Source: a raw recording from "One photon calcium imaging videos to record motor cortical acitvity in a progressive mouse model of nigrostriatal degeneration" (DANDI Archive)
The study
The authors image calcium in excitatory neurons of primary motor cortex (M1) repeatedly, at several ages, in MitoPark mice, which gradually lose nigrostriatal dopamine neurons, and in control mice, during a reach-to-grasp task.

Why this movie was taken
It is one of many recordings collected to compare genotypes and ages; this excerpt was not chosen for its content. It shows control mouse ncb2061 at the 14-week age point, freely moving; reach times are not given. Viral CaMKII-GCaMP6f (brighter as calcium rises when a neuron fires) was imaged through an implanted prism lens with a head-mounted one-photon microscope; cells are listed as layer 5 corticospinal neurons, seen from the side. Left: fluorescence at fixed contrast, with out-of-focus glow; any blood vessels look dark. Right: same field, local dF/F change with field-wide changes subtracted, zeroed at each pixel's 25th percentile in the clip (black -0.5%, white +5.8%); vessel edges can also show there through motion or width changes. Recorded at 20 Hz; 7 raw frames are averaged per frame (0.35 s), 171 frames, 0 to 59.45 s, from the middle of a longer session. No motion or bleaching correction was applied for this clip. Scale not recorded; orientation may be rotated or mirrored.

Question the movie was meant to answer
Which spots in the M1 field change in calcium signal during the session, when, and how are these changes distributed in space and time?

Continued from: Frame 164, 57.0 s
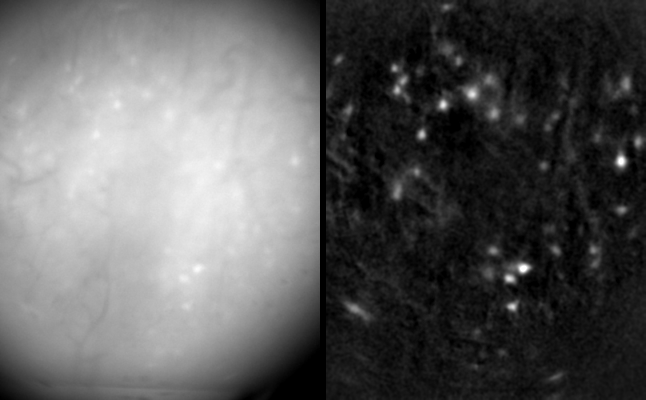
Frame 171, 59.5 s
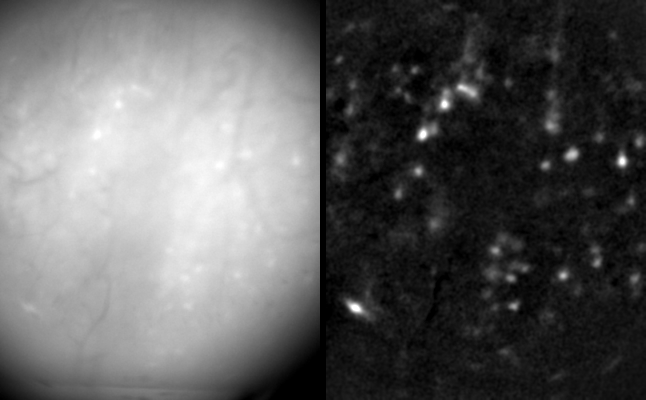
Corticospinal activity stays high as the clip ends, while its members keep changing. The two deep somata, near saturation at 57.0 s, fade stepwise to a weak group by 59.5 s, fitting tapering spiking plus calcium clearance. Nearer the putative pia, the arc's first soma refires to a peak near 58.1 s as the cell farther along dims. The soma below it then climbs from 58.8 s to saturate, clear in raw fluorescence. On the right, two somata peak near 58.1 s and a neighbour overtakes them by 59.5 s, while the far-right soma refires to a peak near 59.1 s. The broad streak then seen above the upper one of the two could be its dendrite, overlapping cells or a vessel edge.

The left-side blur resolves into two compact spots, supporting overlapping cells, though refocusing may help. The lower-left elongated signal climbs without a break and brightens in raw fluorescence, and displacement of the tissue does not reproduce it, which favours calcium. Its 3 s rise is slow beside the roughly 1 s of a typical soma here, and it is about twice as long as one, so either a tilted, steadily firing neuron or a non-neuronal cell is possible.

Across the minute, neighbours are often out of step and many cells are recruited more than once. Without reach times, the motor role of this firing remains unknown.

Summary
M1 corticospinal neurons integrate cortical, thalamic and dopamine-modulated input and send spikes to the spinal cord. Each spike admits calcium, which GCaMP6f reports with a slower decay. In this control mouse, firing was sparse at any moment but its members kept changing. A partly active population at 0 s gave way to rises in activity near 9, 14, 20, 24 to 26 and 37 s, each with recruitment spread over a second or more, and then to the largest and longest rise, from 54 s to the end. Quieter spells fell near 11, 18.5, 33.6 and 40 s. Different parts of the field dominated in turn: the right side at 13.6 to 17.8 s, the upper left at 26.2 to 29.0 s, a deeper right-hand soma and its neighbour at 47.6 s, and upper-left and deep groups at 55.6 s. Some somata stayed bright for seconds, probably through continued or repeated spiking, and many were re-recruited, sometimes with different companions. Processes running from bright somata toward one side are probably apical dendrites, which suggests where the pia lies. Vessel edges also changed, partly through local width changes and, after 51 s, through a sustained sideways tissue shift, without clear links to firing.

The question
The movie partly answers it. About 180 spots change clearly; most are compact somata, and about three quarters lie in the half of the field nearer the putative pia. A typical bright episode lasts about 1 s, and about half of the spots have two or more. Before about 51 s, the ups and downs of the population are no larger than if each spot kept its own independent timing; only the final rise is clearly more coordinated. Apart from immediately adjoining spots, whose signals can overlap, nearby cells are barely more correlated than distant ones, and activity is not handed to close neighbours more often than expected by chance. At 17.8 s activity is mainly in the upper field; at 29.0 s it includes a top-left pair and separate deeper cells; at 49.7 s it includes upper cells and a fading deeper pair; at 59.5 s it spans the upper-left chain, right-hand cells and a weakening deep group. Exact cell counts, spike timing and depths remain uncertain because of overlap, motion, 0.35 s averaging and missing scale. Subtracting field-wide changes could also hide shared activity. Without reach times or comparison animals, the movie cannot address motor role, genotype or age.

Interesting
First, adjacent neurons often fire out of step. Three close top-left cells, active at different times between 22 and 51 s, are almost uncorrelated. This could mean separate inputs or different excitability. I am fairly confident of the timing difference, but not its cause. Motion-corrected source extraction, then two-photon imaging with input mapping, could test it.

Second, some cells stay active for seconds, notably one top-left soma from 35.3 to 39.9 s, whose raw signal rises at least three times within that period. Repeated spiking is likely, perhaps for posture or prolonged movement, but slow calcium clearance limits certainty. Unsaturated traces aligned to video and muscle recordings, with simultaneous electrophysiology in some cells, would help.

Third, an elongated lower-left signal grows from 55.3 to 59.5 s, far from the main groups. It brightens in raw fluorescence and tissue displacement does not reproduce it, so a calcium rise is likely. It climbs over about 3 s without a break, slower than a typical soma here, so its source is uncertain: a tilted, steadily firing neuron, a dendrite, or an ectopically labelled glial cell, since astrocyte calcium elevations can last several seconds [PMC5524333]. A longer recording, a calcium-insensitive reference signal and post hoc histology could identify it.

